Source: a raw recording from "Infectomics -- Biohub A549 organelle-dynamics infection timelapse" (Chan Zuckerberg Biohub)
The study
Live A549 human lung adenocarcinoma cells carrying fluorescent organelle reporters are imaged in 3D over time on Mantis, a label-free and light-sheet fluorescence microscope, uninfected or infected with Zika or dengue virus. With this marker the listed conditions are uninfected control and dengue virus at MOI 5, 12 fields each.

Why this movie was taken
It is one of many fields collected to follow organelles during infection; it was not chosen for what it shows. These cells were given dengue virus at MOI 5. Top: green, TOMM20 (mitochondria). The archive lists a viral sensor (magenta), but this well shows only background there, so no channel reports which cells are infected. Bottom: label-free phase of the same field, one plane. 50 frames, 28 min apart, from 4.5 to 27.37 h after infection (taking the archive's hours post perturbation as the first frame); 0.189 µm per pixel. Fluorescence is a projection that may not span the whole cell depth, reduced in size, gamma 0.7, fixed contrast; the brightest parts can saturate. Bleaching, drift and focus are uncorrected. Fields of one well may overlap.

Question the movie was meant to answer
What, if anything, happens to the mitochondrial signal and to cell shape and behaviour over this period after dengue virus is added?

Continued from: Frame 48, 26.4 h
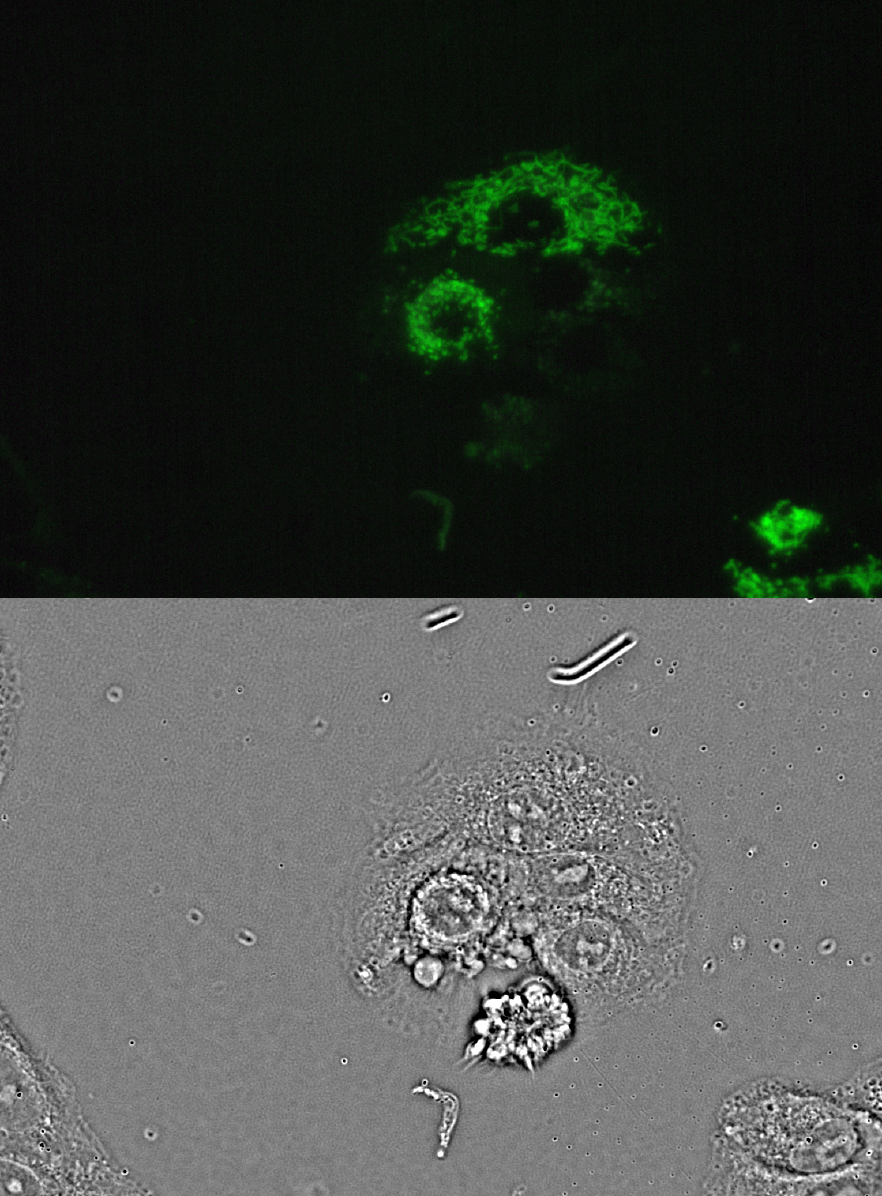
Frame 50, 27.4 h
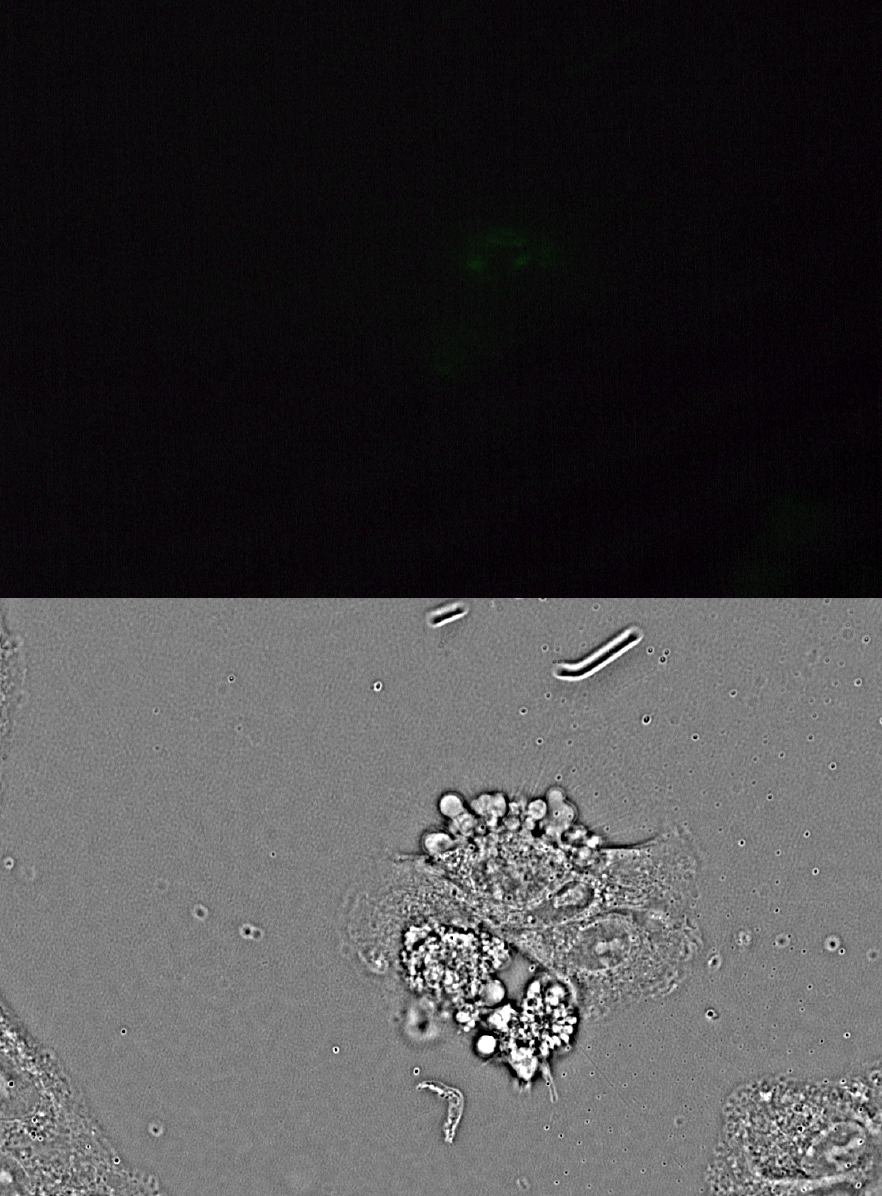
The upper bright cell now collapses as well, the third in this island in just over three hours. Unlike its neighbour's, its mitochondria were not fragmented beforehand: at 26.9 h it is still spread, with a loose net of long, curved TOMM20 tubules around its nucleus. By 27.4 h its free margin has pulled in, leaving taut strands at its flanks and a row of large, smooth blebs. Early apoptosis is likely, given the blebbing, but one frame cannot exclude another form of contraction. Its mitochondrial response is unseen, because fluorescence is blurred and nearly lost across the whole field, debris included. Uninfected fields lose it in the same frame, so this is an imaging failure rather than loss of TOMM20.

The neighbour shrinks into a ball of blebs by 26.9 h, with sparser, dimmer mitochondrial dots, supporting apoptosis. The granular sheet beside it persists and carries faint TOMM20 specks, so much of it is probably the inner dim cell's lamella.

The inner dim cells and the cells outside the island stay spread. Death is therefore clustered. Two uninfected fields on the same imaging schedule show no such lasting collapse by this time, which makes light damage alone a weaker explanation and favours infection or its consequences. Without infection data for these cells, the cause stays open.

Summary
An A549 island remodels its mitochondria with cell shape for about 20 h, then loses three cells. TOMM20 marks mitochondrial outer membranes, whose arrangement depends on fusion, fission and transport, probably along microtubules. From 4.5 to 15.2 h, the upper bright cell's tubules extend and retract as its margin spreads, ruffles and contracts. The cell cycle continues in three places: the lower-left cell divides at 5.9–6.4 h, a dim island cell at 9.2–9.6 h, and the compact cell near the lower edge at 12.9–13.4 h, sharing scattered mitochondria between its daughters. Mitochondria in both bright cells become shorter overall, resolved pieces falling from about 7–8 µm in the first hours to about 5 µm at 24–26 h. A dim cell collapses into blebs at 24.1 h, the bright neighbour by 26.4 h, with punctate mitochondria, and the upper cell by 27.4 h, after its network had opened into longer tubules at 26.4–26.9 h. Apoptosis is likely for the first two and plausible for the third, seen collapsed in only one frame. The inner dim cells and those outside the island remain spread.

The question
The movie answers partly. It shows what happened, but not which cells were infected. Mitochondria show no sustained, shared elongation, and no collapse through 24.1 h (compare 4.5, 11.5, 18.0 and 24.1 h). Their slow shortening is not evidence for dengue: in two uninfected fields, resolved pieces also fall from about 7 to about 5 µm. Cells protrude, divide and stay spread until clustered collapse begins at 24.1 h. The clearest mitochondrial change is the bright neighbour's shift from short rods and tubules at 26.0 h to perinuclear dots at 26.4 h, together with its collapse. Death is where the conditions differ. The two uninfected fields show many divisions but no lasting collapse by 27.4 h, while two other fields of this dengue well show repeated collapse from about 16.6 and 19.4 h, and a field of another dengue well shows it by 20.4 h. This favours infection over light alone, but few fields and one uninfected well were compared. The near-total fluorescence loss at 27.4 h, also seen in uninfected fields, is an imaging failure.

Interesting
1. Three cells in one island collapse in just over three hours, and collapse in another field of this well is clustered too. Local viral spread, a signal from dying cells or shared stress could explain this. The clustering is clear, its cause is not. Test by mapping deaths against viral antigen and caspase-3/7 reporters in infected, uninfected and unilluminated wells, with and without caspase inhibition.

2. The first cell to die is one daughter of the 9.2–9.6 h division, while its sister stays spread at 27.4 h. Sisters may differ in viral load or death threshold. I am fairly sure of the lineage, since both nuclei keep their places from frame to frame. Test with nuclear tracking and single-cell viral RNA staining.

3. The two bright cells die with opposite mitochondrial preludes: one is still in short rods half an hour before it turns to dots, the other's network lengthens, from about 5 to between 7 and 8 µm, in the hour before it collapses. Stress-induced fusion, thinning of the cell or different routes to death could explain this. In A549 cells dengue protease cleaves mitofusins (PMC4696832), which would predict shortening rather than lengthening. Confidence is low, from one cell each. Test with photoactivated matrix GFP for fusion and a cytochrome c release reporter, in infected and control wells at several light doses.

